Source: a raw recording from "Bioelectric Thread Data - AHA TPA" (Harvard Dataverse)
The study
Fibrin threads seeded with human iPSC-derived cardiomyocytes (WTC-GCaMP6f) are meant to carry excitation between pieces of heart tissue. Here one isolated, perfused healthy rat heart received three sutures in turn; repeated trials are not independent samples.

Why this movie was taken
It is one of several suture 3 trials, paced or unpaced, testing delivery by stitching; it was not chosen for its content. The left ventricle is viewed. Left: raw fluorescence, grey (inferred green camera, gamma 0.7). Right: dF/F, 0-29.8%, square-root scale, black-purple-orange-pale yellow, against a running 4 s baseline, lightly smoothed and damped in dim areas. The channel mixes GCaMP6f calcium (human cells only) with weak di-4-ANEPPS voltage from the rat heart (1-2%, brightening on depolarisation). 546 frames of 30 ms, each averaged from 1 ms frames, cover 0-16.38 s. About 33 µm per pixel before 3x enlargement. Eight stimuli: 0.54 s, then every 2.000 s. The electrode was repositioned beforehand; its site is unrecorded (probably the suture), as is any contraction blocker. Motion is uncorrected, so flicker at edges may be movement, and glow beside tissue scattered light. No structure is labelled.

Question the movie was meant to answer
Does fluorescence in the sutured heart change during 0.5 Hz pacing, and if so where and when relative to the stimuli?

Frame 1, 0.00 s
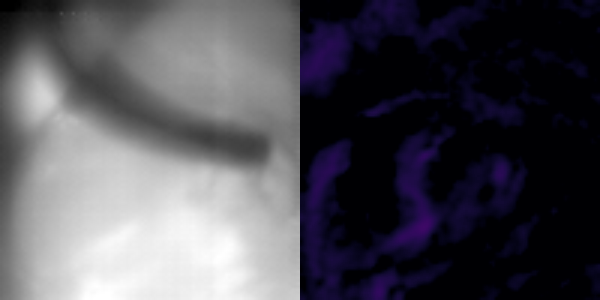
A rat left ventricle, kept alive by perfusing its coronaries, carries a fibrin thread seeded with human stem-cell-derived cardiomyocytes. In ventricular muscle, sodium-channel depolarisation spreads through gap junctions, and the resulting calcium entry triggers release from the sarcoplasmic reticulum and contraction. Human cells on the thread should do the same, more slowly, and only they carry GCaMP6f, whose brightening reports cytosolic calcium. The rat muscle contributes only a weak di-4-ANEPPS voltage signal of 1-2%, so a large, local, stimulus-locked rise would point to the graft, provided tissue movement does not mimic it. The 0.5 Hz pacing asks whether these cells respond to each stimulus; it cannot alone show that they are coupled to the host, because an electrode at the suture could excite them directly.

The first stimulus is still 0.54 s away, and no strong calcium transient is under way: dF/F is low and patchy. The faint bands following tissue contours are probably slight movement or the host's own activity, and the small patch on the ventricle beside the shaft of the dark rod, well back from its tip, cannot yet be assigned to human cells. The rod is very probably the electrode, since it is absent from an unpaced trial and sits elsewhere in the previous paced one. The bright ventricular surface shows resting dye and tissue fluorescence, not excitation, and the thread itself cannot be clearly identified.

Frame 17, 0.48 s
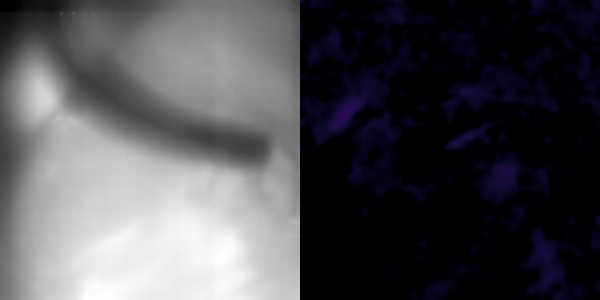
The human cells still show no strong calcium transient, as expected with the first stimulus 0.06 s away, so this interval gives an unpaced baseline. The rat ventricle, however, is probably beating on its own. The contour-following bands fade by 0.15 s, a brief, diffuse rise of about 0.5% covers nearly the whole ventricle at 0.21 s and is almost gone by 0.24 s, similar bands return at 0.30-0.36 s, and most are gone again now.

The order fits one heartbeat: di-4-ANEPPS reports a fast depolarisation everywhere at once, and contraction follows about 0.1 s later, shifting bright and dim tissue into bands. Sinus-node pacemaking in an isolated rat heart gives several beats per second, about five in one study (PMC3953749), so a return after about 0.3 s is plausible, but a single voltage rise cannot establish a rhythm.

The small patch near the rod's shaft persists rather than firing as a discrete transient, so it remains unassigned. Any graft response must stand out from this host activity and follow the stimuli.

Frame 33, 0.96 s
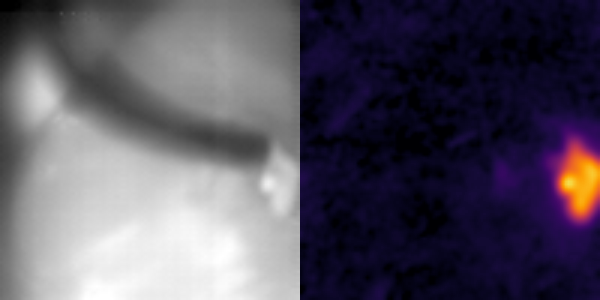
The human cardiomyocytes in the suture have very probably fired their first calcium transient of the movie. A spot beside the rod's tip brightens by 0.57 s, just after the 0.54 s stimulus. Activity then extends away from the tip through a lobed mass, reaching its far end by 0.72 s, and dF/F peaks near the top of the scale, at about 0.78 s by the tip and 0.87 s at the far end. The mass brightens in place in the raw image too, which argues against movement and for GCaMP6f, since rat voltage dye could not give so large a signal.

A small side lobe joins last, reaching half its height about 0.12 s after the tip, and peaks at 0.90 s as the main mass starts to decline. Its whole transient is shifted later, which suggests delayed activation. Onset at the tip fits direct stimulation there, so host coupling is not shown.

The rat ventricle brightens broadly at 0.54 s and again at 0.90 s. With the earlier rise at 0.21 s these beats are evenly spaced, about 0.34 s apart, so the one at 0.54 s was probably due anyway rather than paced. The patch noted earlier lies apart from this mass. It brightens by about 0.5% as the graft peaks, probably partly scattered graft light.

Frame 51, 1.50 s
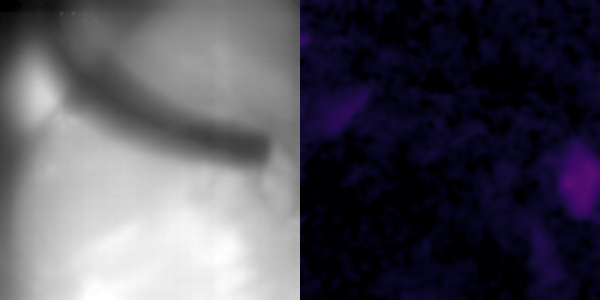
The human cells are clearing the calcium from their first transient, probably through SERCA uptake into the sarcoplasmic reticulum and sodium-calcium exchange. GCaMP6f dF/F falls steeply until about 1.3 s, then tails off slowly, leaving a weak residue of about 5% of the peak at 1.50 s. Clearance keeps the order of activation: the cells beside the tip pass half-decay at about 1.0 s, the far end and side lobe 0.09-0.11 s later. Each region's transient lasts about 0.34-0.37 s at half height, as expected when each cell removes its own calcium at a similar rate after starting at a different time.

The rat ventricle brightens broadly at 1.23 s with no stimulus due until 2.54 s, so this is a spontaneous beat reported by di-4-ANEPPS. Rises at 0.21, 0.54, 0.90 and 1.23 s make a regular cycle of about 0.34 s, so the beat at 0.54 s was very probably spontaneous rather than paced. The graft does not refire at 1.23 s, though it may be refractory. Its silence at 0.21 s, when rested, is stronger evidence against host beats driving it.

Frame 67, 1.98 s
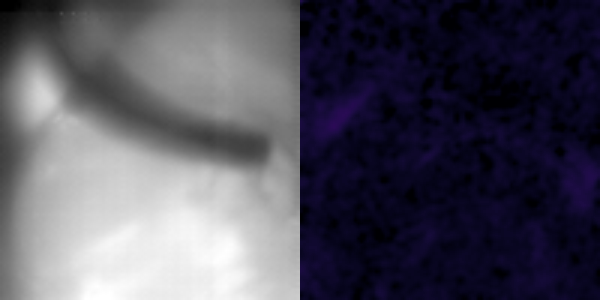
The human cells have almost finished clearing calcium. GCaMP6f dF/F in the graft fades steadily after 1.50 s and is barely above background at 1.98 s, about 1.4 s after the stimulus. Immature stem-cell-derived cardiomyocytes generally remove calcium slowly because their sarcoplasmic reticulum and SERCA uptake are underdeveloped, although the indicator's own kinetics may add to the tail. With 0.56 s left before the next stimulus, 0.5 Hz pacing leaves room for nearly full recovery.

The rat ventricle beats twice more, brightening broadly at 1.56-1.59 s and again at 1.92 s. Both fall on the 0.34 s cycle already running before the first stimulus, about 175 beats per minute, so the host has its own steady rhythm. The graft keeps declining through these beats apart from a brief rise of about 0.3%, no larger than the ventricle's own, which is probably host light under or around it. More than 1 s after firing, its cells have probably regained excitability, so this further weakens the case that host beats drive them. The faint streaks elsewhere wax and wane without a calcium-like time course, favouring movement.

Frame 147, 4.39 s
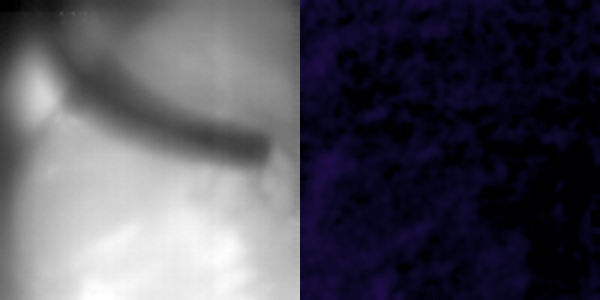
The human cells have fired a second full calcium transient, so the response repeats with pacing. The graft is quiet at 2.37 s, brightens first beside the rod's tip at 2.58 s, 0.04 s after the 2.54 s stimulus, and by 2.80 s GCaMP6f dF/F is near the top of the scale through most of the same lobed mass. The raw image brightens there too, and no extra transient appears. One response per stimulus, again starting at the tip, fits capture better than chance spontaneous firing, but two cycles do not exclude coincidence.

Activation takes the same route: the far end reaches half height about 0.07 s after the tip, and the side lobe about 0.04 s after that. Calcium clearance also repeats: the signal has fallen substantially by 3.19 s, is weak by 3.58 s and is near background by 4.00 s. The side lobe's later decline mirrors its later start, suggesting a stable delay in its activation. The graft is at rest by 4.39 s; its slightly darker area may reflect the running baseline.

The rat ventricle keeps its own rhythm, with beats about 0.34 s apart throughout. The beat nearest the stimulus comes 0.08 s after it, on schedule, so neither the pulse nor the graft's firing visibly resets the host.

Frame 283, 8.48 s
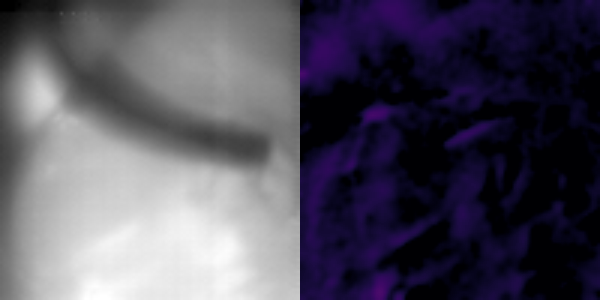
The human cells respond to both the 4.54 and the 6.54 s stimulus with full calcium transients, so capture now looks reliable and chance firing unlikely. Each starts beside the rod's tip. At 4.66 s the tip is bright, the main mass is rising and the side lobe is dark; at 6.73 s the main mass is strong while the lobe is still dim. By 6.97 s the lobe has caught up, and its late start is now seen in all four responses, supporting a fixed activation delay, perhaps from weaker coupling or a longer path.

Clearance is also preserved: the second transient is weak by 7.48 s and near background by 7.99 s, with no obvious fatigue or calcium build-up. The graft is at rest again at 8.48 s, just before the next stimulus.

The rat ventricle beats steadily except once: a beat at 5.80 s comes only 0.15 s after the last and is followed by a longer gap of 0.45 s, a premature beat. No stimulus falls near it and the graft, 1.26 s after its own, does not fire, so neither pacing nor the graft explains it. The rested graft also stays silent after the beats at 6.25, 7.96 and 8.29 s. The patch on the ventricle below the graft brightens and dims with every host beat, favouring tissue movement there.

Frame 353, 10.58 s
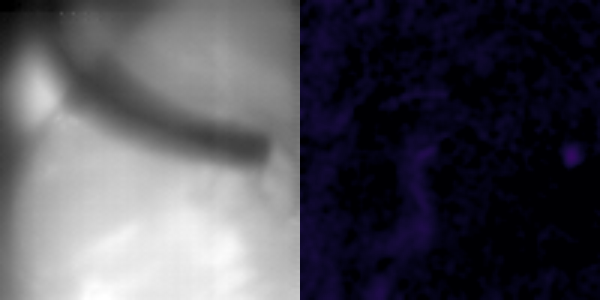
The human cells answer the 8.54 s stimulus with another full calcium transient and have just begun responding to the one at 10.54 s. At 10.58 s, about 0.04 s after that pulse, GCaMP6f brightens only in a small spot beside the rod's tip, where the first transient also began, and the rest of the mass is still at rest. A repeated origin and short delay strengthen the case for capture at the electrode, with excitation then probably passing cell to cell through gap junctions.

The rat ventricle shows no broad rise as this spot appears. Its last beat was at 10.34 s, about 0.2 s before the pulse, so the graft starts without a host beat. Around the 8.54 s stimulus, too, the host keeps its cycle of about 0.34 s, beating 0.10 s after the pulse when its next beat was due. The graft is therefore being stimulated directly, and host excitation does not bring the signal to it.

Calcium handling is unchanged: dF/F is near maximal at 8.84 s, well down at 9.17 s with the side lobe again slightly brighter than the tip and far end, weak by 9.53 s and at background by 10.22 s, so the cells recover fully before the next pulse.

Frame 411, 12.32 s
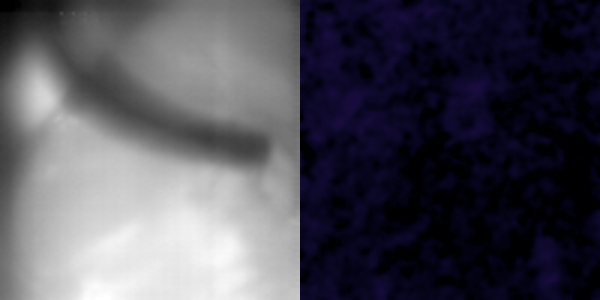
The human cells complete their response to the 10.54 s stimulus: the small start beside the electrode tip has become a full calcium transient by 10.88 s, with GCaMP6f near maximal throughout the graft. Excitation has spread in order from the captured cells. The tip reaches half height 0.12 s after the pulse, the middle of the mass at 0.165 s, the far end at 0.19 s and the side lobe last at 0.23 s, although it lies nearer the tip than the far end does. The lobe is therefore probably reached by a roundabout or poorly coupled path. The faint halo over neighbouring ventricle grows weaker with distance and is probably scattered graft light, not host activation.

Clearance follows the usual course: the signal is well down at 11.15 s, weak by 11.45 s and lost in the background by 12.02 s. The side lobe again declines late.

The rat ventricle first beats 0.14 s after the stimulus, exactly when its own 0.34 s cycle would bring it, and keeps that rhythm through the transient. The beat at 12.02 s, with no stimulus due until 12.54 s, is spontaneous. The graft, almost 1.5 s after its own stimulus, is silent at 12.32 s, when a triggered transient should still be strong. This beat evidently did not drive it, and the graft's firing did not visibly advance the host.

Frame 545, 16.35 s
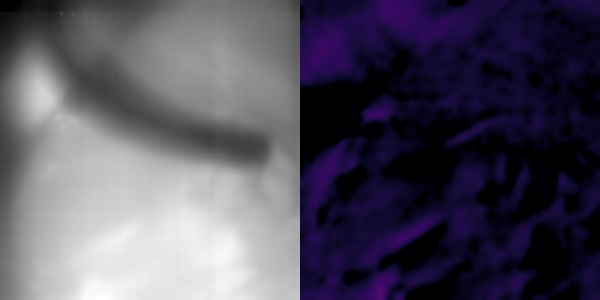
The human cells answer the last two stimuli, at 12.54 and 14.54 s, with complete calcium transients. Both begin beside the electrode tip: at 12.60 s and 14.61 s GCaMP6f brightens only there, and by 12.84 and 14.85 s the whole mass is bright, the side lobe still slightly dimmer. This supports local capture followed by spread through the graft, probably via gap junctions. Clearance is unchanged, leaving a weak signal at 15.60 s and almost none at 15.87 s.

The rat ventricle ignores these pulses. Its beats stay about 0.34 s apart, coming 0.17-0.18 s after each stimulus when due. The pulses fell 0.15-0.17 s after a host beat; in the previous trial, with the electrode elsewhere, pulses at similar delays drove an early host beat each time. Ventricular muscle was therefore probably excitable here, yet neither the stimulus nor the firing graft visibly excited it. In the other direction, a host beat at 16.08 s leaves the rested graft silent. The contour-following bands that remain at the end are probably contraction or a slow shift of the heart.

Across the movie all eight stimuli evoked full transients of nearly equal size, and none of about 48 host beats evoked one. The graft is viable and excitable after stitching, but is functionally separate from the host here.

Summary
Human cardiomyocytes on a sutured thread act as a small excitable tissue beside the electrode (very probably the dark rod). Depolarisation presumably opens calcium channels, the sarcoplasmic reticulum releases more calcium, and GCaMP6f reports the rise. The graft rests until the 0.54 s stimulus, brightens beside the tip by 0.57 s, activates to its far end by 0.72 s and peaks at 0.78-0.90 s, the side lobe last. Calcium falls steeply until about 1.3 s, in the same order, and is almost cleared by 1.98 s, probably through SERCA and sodium-calcium exchange. All eight stimuli evoke such a transient, with nearly equal amplitude and timing and no extra firing. The rat ventricle beats on its own: about 48 brief, broad di-4-ANEPPS rises come 0.33-0.35 s apart (about 175 per minute) from before the first stimulus to the end, broken only by one premature beat at 5.80 s. Contraction probably produces much of the contour-following banding. These beats do not trigger the graft, and the graft does not visibly shift them.

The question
Yes: fluorescence changes strongly with every stimulus, in the graft beside the electrode tip. GCaMP6f is detectable there about 0.04 s after a pulse, reaches half height at 0.12-0.13 s by the tip, 0.19-0.20 s at the far end and about 0.23 s in the side lobe, peaks near 0.3 s, is down to a tenth by 0.8-0.9 s and returns near baseline by about 1.4 s. The movie answers whether, where and when clearly for the visible graft, though the graft reaches the edge of view. The heart's own fluorescence also changes, by about 0.5%, but with its spontaneous beats and not with the stimuli: the first host beat after a pulse comes anywhere from 0.02 to 0.18 s later, always when already due. In the previous trial, with the electrode elsewhere, every pulse drove a host beat about 0.02 s later and no large graft transient appeared. The stimulus here therefore captures the graft and not the ventricle, and no conduction in either direction is seen.

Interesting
1. Excitation appears to cross the graft slowly. From tip to far end takes 0.065-0.08 s over roughly 0.5 mm at the stated scale, or 1.6 mm if the view is 10 mm wide, suggesting about 1-2.5 cm/s. In guinea pig hearts, human stem-cell grafts averaged under 10 cm/s against about 50 cm/s in ventricle, perhaps from scarce connexin-43 (PMC7523067). Confidence in the order is high, in the speed low, because calcium lags voltage, blur matters and the scale is uncertain. Test with 1 ms voltage mapping and connexin-43 staining.

2. The side lobe is the last part to activate on every beat, although it lies nearer the tip than the far end does. Its transient lasts no longer than elsewhere (about 0.34 s at half height against 0.34-0.37 s), so late arrival is more likely than slow calcium handling. A roundabout strand or weak coupling could explain it. Pace from the lobe: a coupling delay should follow the new pacing site.

3. The graft and the heart behave as two separate tissues. Host beats never fire the rested graft. Stimuli at 12.54 and 14.54 s fire the graft 0.15-0.17 s after a host beat, when pulses in the previous trial could still capture the ventricle, yet the host does not respond. Sutured human patches on rat hearts were likewise uncoupled in all six imaged at four weeks (PMC4498815). Newly stitched cells may lack gap junctions with host muscle, or fibrin may separate them; neither is seen here. Compare coupling hours, days and weeks after stitching.

4. The graft fires no visible spontaneous transients between stimuli, although stem-cell-derived cardiomyocytes often beat alone; those uncoupled patches fired at about 68 per minute (PMC4498815). Its intrinsic rate may be below 0.5 Hz, or pacing may suppress it. The silence is clear, its cause uncertain. Record this same region unpaced for long periods before and after stitching.

